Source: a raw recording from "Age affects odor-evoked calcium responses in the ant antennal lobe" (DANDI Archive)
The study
The authors image odour-evoked calcium signals in the antennal lobe of living clonal raider ants (Ooceraea biroi, clonal line B), asking whether odour coding differs between young, nurse-like workers (about two weeks old) and older, forager-like workers (about two months old). The collection covers five general odorants, two alarm pheromones and the solvent, with odours at 3% or 48% in paraffin oil.

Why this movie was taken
It is one of many trials, not chosen for what it shows: a 61-day-old worker given 3% 3-hexanone, a general odorant, triggered from 2.4 to 7.4 s. GCaMP6s labels Orco-positive olfactory sensory axons in the glomeruli. Right antennal lobe; up is lateral, right is anterior. Top row: mean of 4 planes 25-70 µm deep; bottom: mean of 4 planes 85-130 µm deep. Left: fluorescence, contrast set per row. Right: dF/F against the first 3 volumes (dark grey no change, brighter a rise, black a fall). 40 volumes, 1.21 s apart, 0 to 47.18 s; 0.385 µm per pixel. Only 8 of 33 planes are used. Planes are aligned in x and y; depth motion and bleaching are uncorrected and can cause mottling or dimming.

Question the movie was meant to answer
Does calcium in the sensory axons change with this odour in this older ant, and if so where, when and for how long?

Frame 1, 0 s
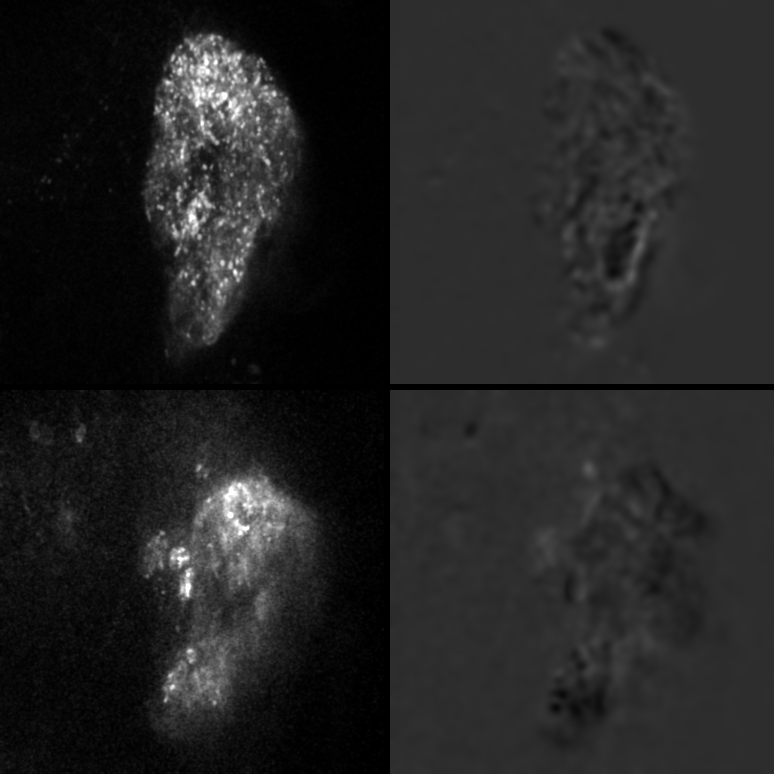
The antennal lobe is the ant's first olfactory relay. Sensory neurons in the antenna use Orco together with an odorant receptor, forming an odour-gated cation channel. Their axons run to the lobe and, as in other insects, those sharing a receptor generally converge on the same glomerulus, where they synapse onto projection neurons and local interneurons. Spikes reaching the terminals open voltage-gated calcium channels, and GCaMP6s brightens, so this movie reads sensory input to the lobe rather than its output. 3-Hexanone, a small ketone, will test which glomeruli are driven in this older worker, how strongly and for how long.

The lobe is now at rest, 2.4 s before the odour trigger. Resting GCaMP fills the superficial neuropil with dense puncta, probably axon branches and boutons, while the deeper planes show brighter lateral and medial neuropil and a few compact, separate bodies on the posterior side, possibly glomeruli. No glomerulus stands out as active: dF/F is near zero, with fine mottling. The dark medial patch at depth and the dark, bright-edged patch in the superficial medial lobe more likely reflect slight tissue movement than calcium falling, though spontaneous fluctuations are possible. This volume also contributes to the baseline, so small deviations here carry little weight.

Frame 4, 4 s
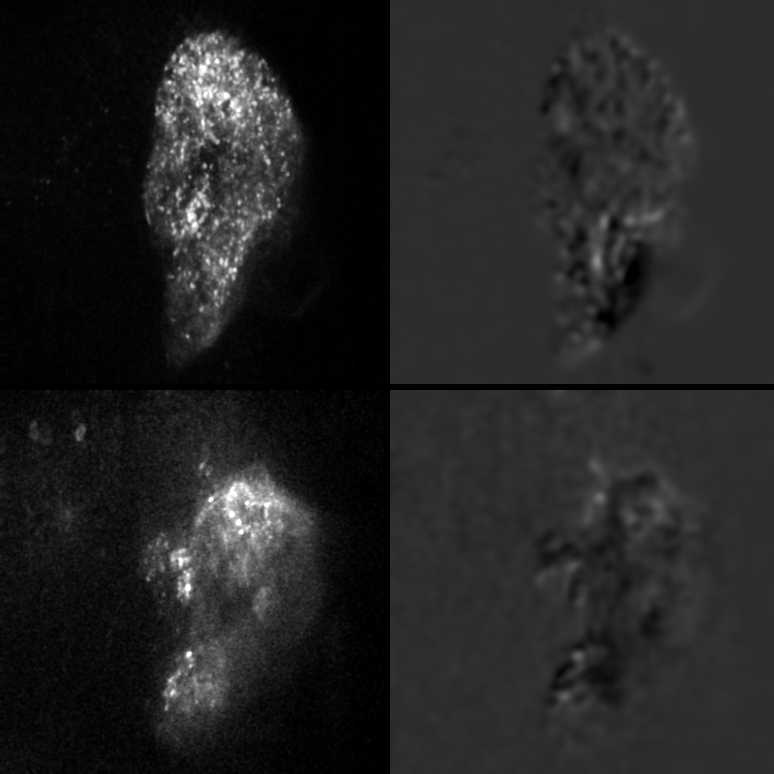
The lobe has physically shifted just after the odour trigger, and no glomerulus yet shows a clear calcium response. The dF/F changes are larger than at rest, but rises and falls lie side by side. The anterior edge of the superficial medial lobe darkens strongly beside bright streaks, its outline narrows, and a faint curved structure appears just anterior to it. At depth, puncta in the lateral neuropil and posterior bodies look rearranged, with mixed bright and dark patches. Active axon terminals should brighten together within a glomerulus, so displacement, partly in depth, fits better. The same medial edge fluctuated before the trigger, supporting the earlier motion reading.

The movement probably comes from muscle, gut or haemolymph pressure; one trial cannot show whether the odour provoked it. Only about 1.2 s has passed since the trigger, so odour travel and GCaMP6s's rise time could still delay a signal, and motion could hide a weak one. The faint lateral brightening at depth remains ambiguous.

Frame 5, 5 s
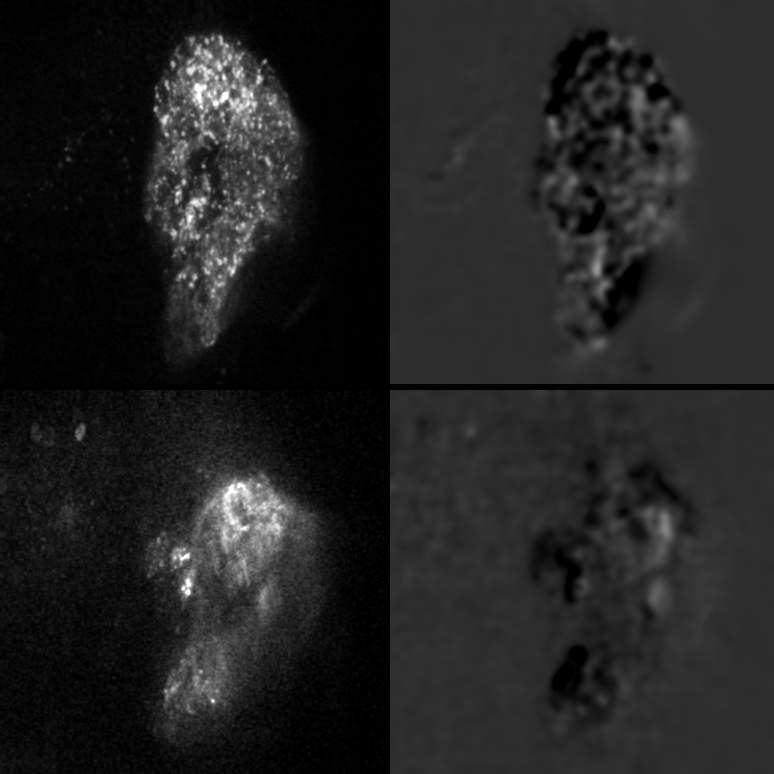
The lobe is still moving, now more strongly in depth, and the first plausible calcium response appears within that motion. About 2.4 s after the trigger, fine rises and falls mottle the whole superficial neuropil, and its posterior-lateral edge darkens. At depth, the posterior bodies and medial neuropil lose bright puncta. Orco axons do not normally share one on/off state across the lobe, so tissue sliding through the imaged planes probably explains most of this. Odour-evoked inhibition is possible but would not readily rearrange puncta.

Two smoother rises stand out in the deep planes: a streak in the anterior part of the lateral neuropil, and a compact oval just medial to it. The oval was already visible at 4 s without a clear rise, and it now brightens fairly evenly, as co-active terminals in one glomerulus might. However, a dark rim on its medial side suggests displacement contributes. Persistence once the lobe settles would favour calcium.

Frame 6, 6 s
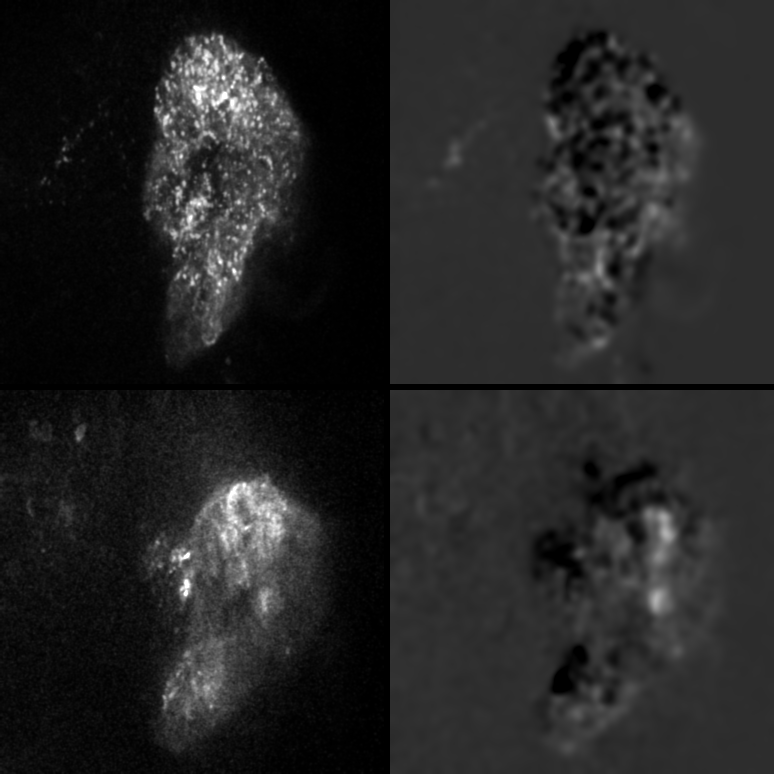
The two candidate responses in the deep planes both strengthen about 3.6 s after the trigger, with the odour still on, so odour-driven calcium entry becomes more plausible. The streak in the anterior lateral neuropil, now about 40% above baseline, and the oval medial to it, about 50% above, form two compact bright foci joined by a fainter band. The dark rim beside the oval has largely gone, which weakens the case for simple sideways displacement. A rise building over successive volumes suits sustained firing of axons in a few glomeruli, read through slow GCaMP6s.

A string of puncta posterior to the superficial lobe has also brightened, roughly doubling its resting fluorescence without changing its layout. Such a rise in place fits calcium entering a few thin processes, probably Orco-positive axons outside the glomeruli, better than a depth shift.

Movement still limits the reading within the lobe. The anterior edge of the superficial medial lobe has partly recovered from its darkening while the deep foci kept rising, so they do not simply track that shift. But the deep lateral edge darkens further, and the posterior bodies and medial patch stay dark, suggesting that depth has changed. The superficial neuropil remains mottled, without a coherent glomerular response.

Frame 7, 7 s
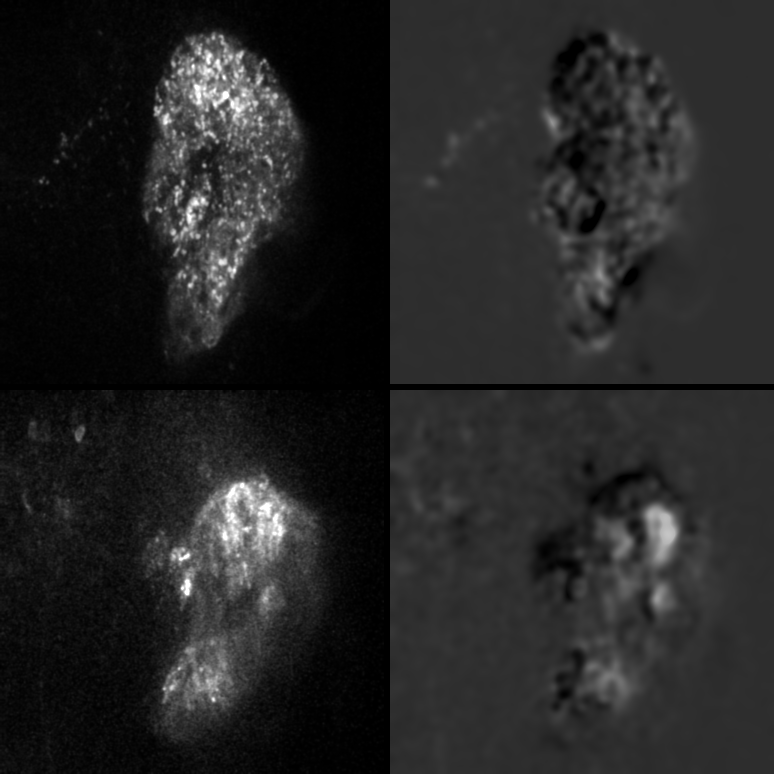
The deep anterior-lateral focus now gives the strongest case so far for an odour response. About 4.8 s after the trigger, just before the odour ends, it has grown into a broad, smooth, bean-shaped rise about 65% above baseline, and the same neuropil is brighter in raw fluorescence. It strengthened as superficial mottling softened and the dark medial patch at depth shrank, both signs that the lobe is partly returning to its resting depth. A displacement artefact should fade with that return, so continued calcium entry into the terminals of one or a few neighbouring glomeruli fits better.

The oval medial to it has separated and dimmed, from about 50% to 36% above baseline, with a dark posterior-medial rim again. It remains a good second candidate: another 3-hexanone trial in this ant shows a rise at the same site, and an ethanol trial shows only a weak, diffuse one. The rim suggests that movement explains part of the dip, though its axons may also be adapting.

A fainter rise just posterior to the main focus has reached about 28% and is probably a weaker input, because it too recurs with 3-hexanone and not with ethanol. A similar rise in the medial neuropil has no such support and could be residual movement. The puncta posterior to the superficial lobe stay bright. The posterior bodies remain dark, and the superficial lobe still shows no coherent glomerular response.

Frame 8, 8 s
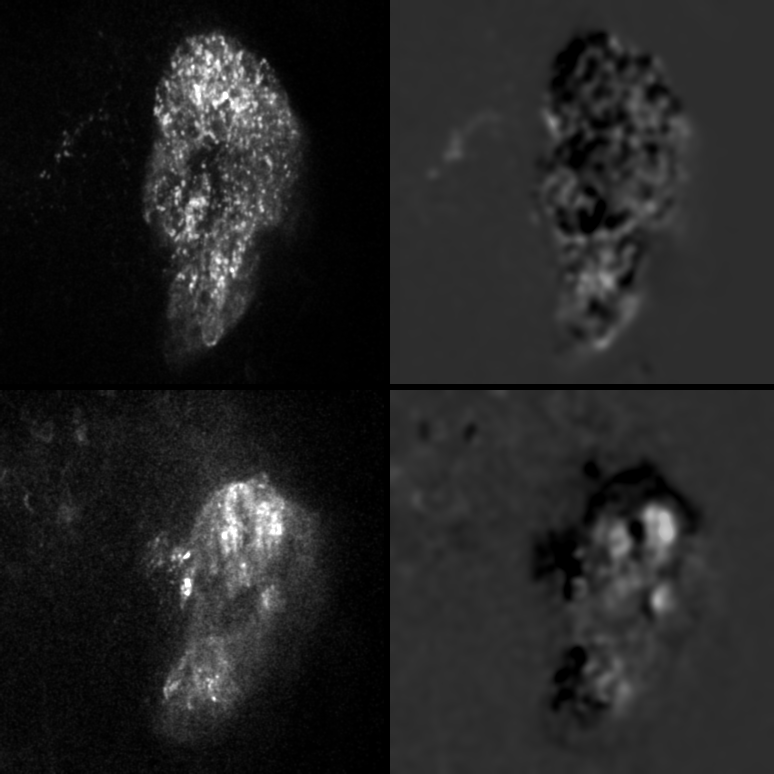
The calcium signal in the deep anterior-lateral glomerular region persists about 1.1 s after the odour command ends. It stays bright but now looks like two adjoining lobes, perhaps neighbouring glomeruli or one structure cut at a new depth. Persistence is expected: residual odour may keep axons firing, and GCaMP6s decays slowly even after calcium entry stops. The fainter rise just posterior to it has strengthened into a distinct focus about 35% above baseline, with a dark gap between them, and the oval medial to them has brightened slightly again, so simple adaptation there is less likely. The posterior focus rises at the same site and time in another 3-hexanone trial of this ant but not with ethanol, so it probably reports a further, weaker glomerular input.

Movement has increased again: the dark deep lateral rim has thickened, the posterior bodies are darker, and the superficial medial lobe's anterior edge has flipped from dark to bright as its outline widened. It may therefore distort the size of these rises, and my reading at 7 s that the lobe was settling was premature. The fainter medial rise at depth has weakened. The puncta posterior to the superficial lobe are at their brightest, about two and a half times their resting level. The superficial neuropil itself remains mottled, without a coherent glomerular response.

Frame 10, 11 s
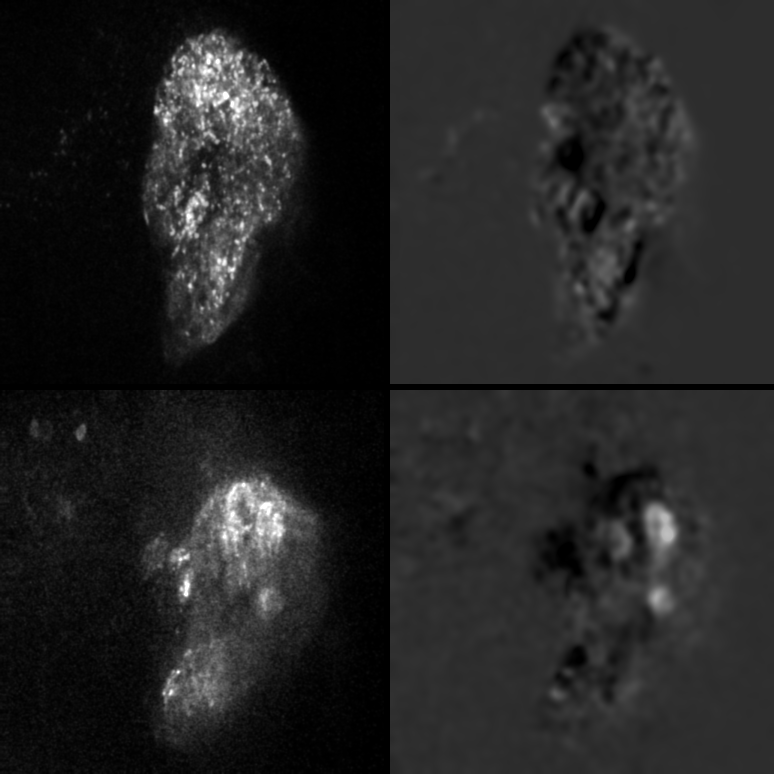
Axons in two deep glomerular regions still hold elevated calcium about 3.5 s after the odour command ended. The anterior-lateral focus is about 53% above baseline, barely lower than at 8 s. The oval medial to it has become a round, evenly bright body, about 44% above baseline and clear in raw fluorescence, and its dark rim has largely gone. Meanwhile the lobe is settling: the dark deep lateral rim has thinned and superficial mottling has softened. Because both rises outlast this partial return, calcium explains them better than displacement.

Such a slow decline probably combines lingering odour or continued axon firing with slow calcium clearance and GCaMP6s decay; this signal cannot separate them. The posterior focus has halved since 8 s, to a faint ring about 17% above baseline. It may be a weaker input that ends sooner, with the change of depth sharpening its fall. The string of puncta posterior to the superficial lobe is fading too, from about 150% to 40% above rest over two volumes, so calcium in those processes clears faster than in the anterior-lateral terminals. The posterior bodies stay dark, and the superficial lobe shows only local dark patches and streaks, without a coherent glomerular response.

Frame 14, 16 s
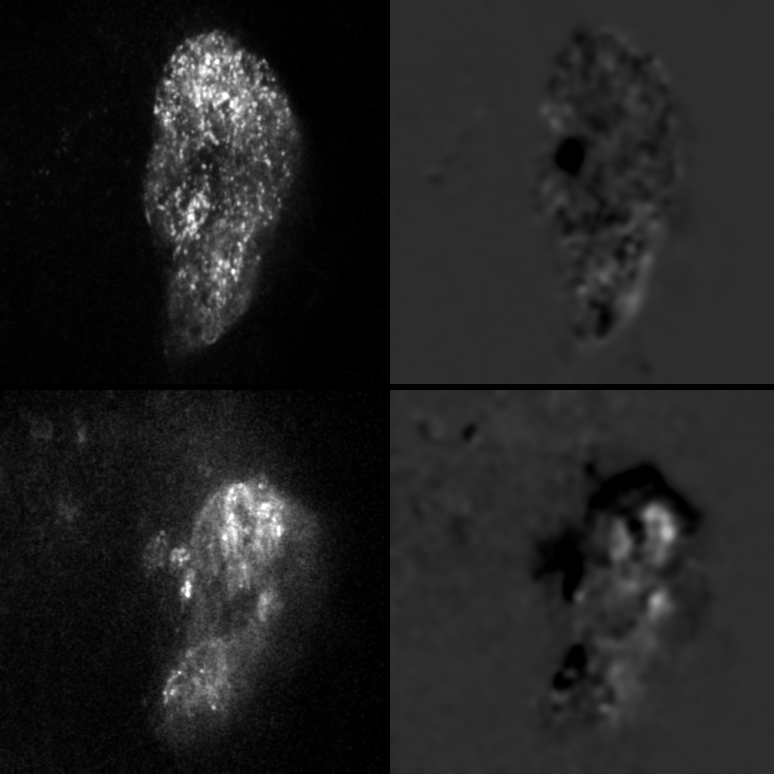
The deep terminals still report elevated calcium about 8.3 s after the odour command ended, but it is falling, at a similar rate in both main regions. The anterior-lateral focus has dropped from about 53% above baseline at 11 s to 38%. The oval medial to it peaked at 12 s, at about 50%, then fell to 30% within one volume and has held near 33%, now smaller and ragged. Measured against their own peaks, each keeps roughly 60%, so there is no sign yet that one set of axons stops firing sooner.

GCaMP6s decay alone should have lowered both signals more by now, so lingering odour, continued firing or a lasting depth offset probably helps sustain them. The offset is real: the dark lateral rim thickened again from about 13 s, and by now cell-like bodies posterior to the lobe have faded while the superficial medial edge has flipped to bright. The posterior focus sat near 12% at 13-15 s and re-brightened to about 21% with this shift, so movement adds to its signal at this moment. The puncta posterior to the superficial lobe had returned to their resting level by about 15 s. The superficial lobe still shows no coherent glomerular response.

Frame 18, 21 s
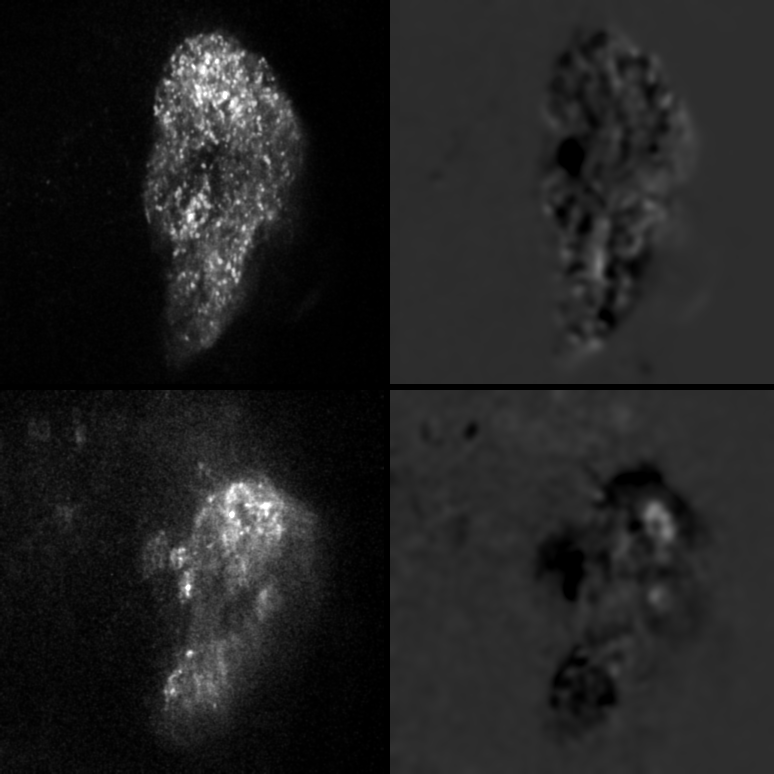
The deep anterior-lateral terminals are declining but still read nearly 20% above baseline about 13 s after the odour command ended, roughly half their 16 s level. Their focus has shrunk to a compact, ring-like rise. It survived another reshuffling of the lobe: the superficial medial lobe's anterior edge went from bright to dark, superficial mottling coarsened, and the faint curved structure seen at 4 s reappeared. Lasting through opposite shifts favours calcium, probably sustained by residual odour or continued firing. But the posterior bodies remain dark, so the lobe has not regained its baseline depth, and a lasting offset may still inflate the signal.

The oval medial to it is weaker overall but erratic, falling to about 12% at 18 s, jumping to about 30% at 19 s and dropping to 10% now. A brief burst of firing is possible, but movement is likelier, so the underlying decay of calcium there can be followed only roughly. The posterior focus has faded smoothly, from about 20% above baseline at 16 s to nothing by 19-21 s. That step-by-step fall suits calcium clearing from a weaker input that ends earlier, although the deep lateral rim also thinned slightly. The superficial lobe shows no coherent glomerular response.

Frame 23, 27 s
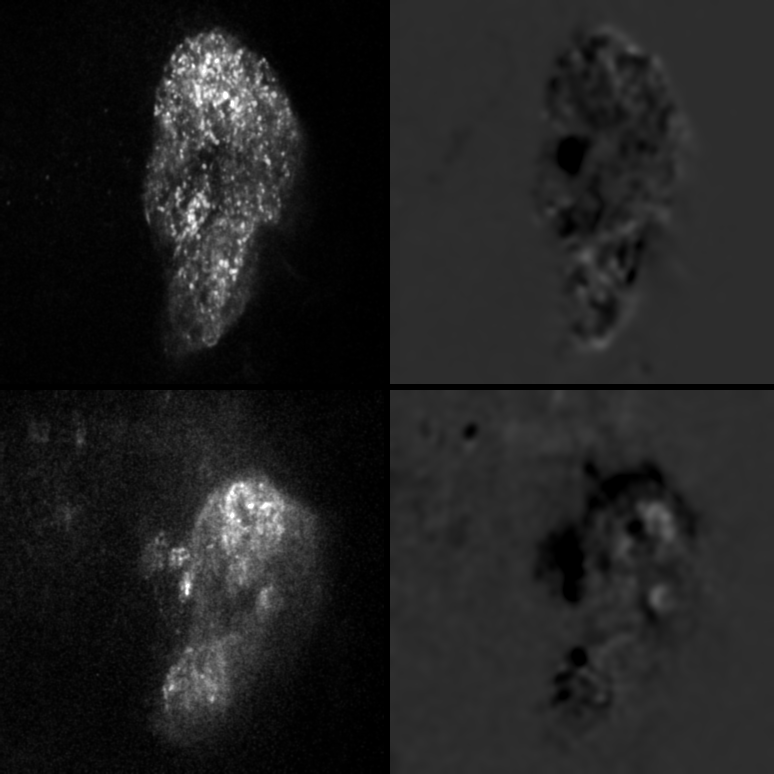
Calcium in the deep anterior-lateral terminals probably continues its slow decline, and about 19 s after the odour command ended it remains modestly above baseline, by about 10%. Their focus strengthened slightly at 22 s, to about 20%, then fell to about 15% at 23-25 s and became paler and more diffuse. GCaMP6s decay alone should be largely over by now, so residual odour, continued firing or the lasting depth offset must contribute. The offset cannot be dismissed, since the posterior bodies and the posterior edge of the superficial lobe stay dark.

The oval medial to it nearly vanished at 23 s, when the dark lateral rim was thick, then rebounded to a compact bright body at 25 s, about 26% above baseline, and has now partly faded to a crescent. With no new odour command and a dark spot beside it, movement explains this rebound better than renewed firing, though spontaneous activity is possible. Its time course is therefore a poor guide to when its axons stop responding. The superficial lobe still shows shifting mottling, without a coherent glomerular response.

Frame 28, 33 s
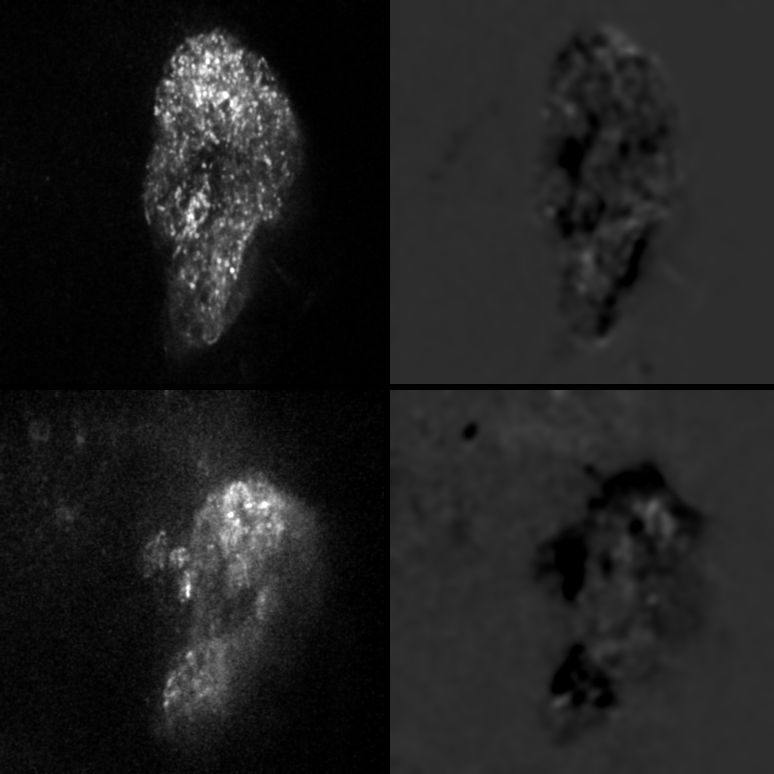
Calcium in the deep anterior-lateral terminals has probably fallen close to baseline, about 25 s after the odour command ended. Their focus is now a small, patchy streak, weaker than at 21 s, when the superficial medial lobe showed the same dark anterior edge and faint curved structure beside it. That rough match in posture makes falling calcium more credible, as expected if odour clears and the axons stop firing. But the dark deep lateral rim has spread anteriorly around the focus, so displacement may exaggerate the loss.

The oval medial to it almost vanished within one volume, by 28 s, and no longer stands out. That drop is quicker than GCaMP6s normally decays, which supports movement as the cause of its 25 s rebound.

The lobe itself is still moving: the whole superficial neuropil mottled strongly at 29 s and largely recovered by the next volume, too brief and widespread for an odour response. The medial patch at depth has darkened again, and the posterior bodies remain dark, probably from the lasting depth offset.

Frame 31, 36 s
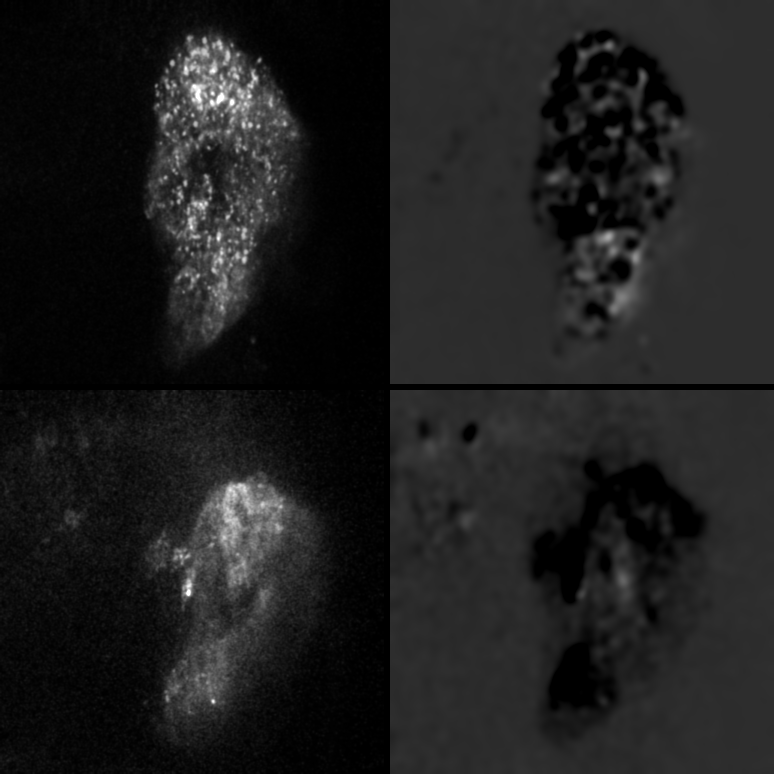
The lobe makes another abrupt movement, probably from muscle, gut or haemolymph pressure, and it leaves calcium in the deep anterior-lateral terminals unreadable. At 34 s their focus was still a weak, patchy arc, slightly clearer than at 33 s, so a small residual calcium signal or depth offset remained. It faded at 35 s and is now almost lost as the dark lateral rim spreads through the surrounding neuropil.

That last drop is not good evidence that the axons fell silent. Within one volume the superficial neuropil, nearly calm at 35 s, breaks into coarse dark and bright patches, its puncta thin out, and the medial lobe's anterior edge flips to bright. At depth, the posterior bodies lose contrast and the medial patch turns almost solidly dark. Displacement in depth explains such a widespread, mixed change better than odour-evoked inhibition, some 29 s after the odour command ended. A narrow streak brightens in the neuropil medial to where the posterior focus had been. It lies about 16 µm from the oval, which stays dim, so it is a different structure; appearing with the lurch, it probably reflects movement too.

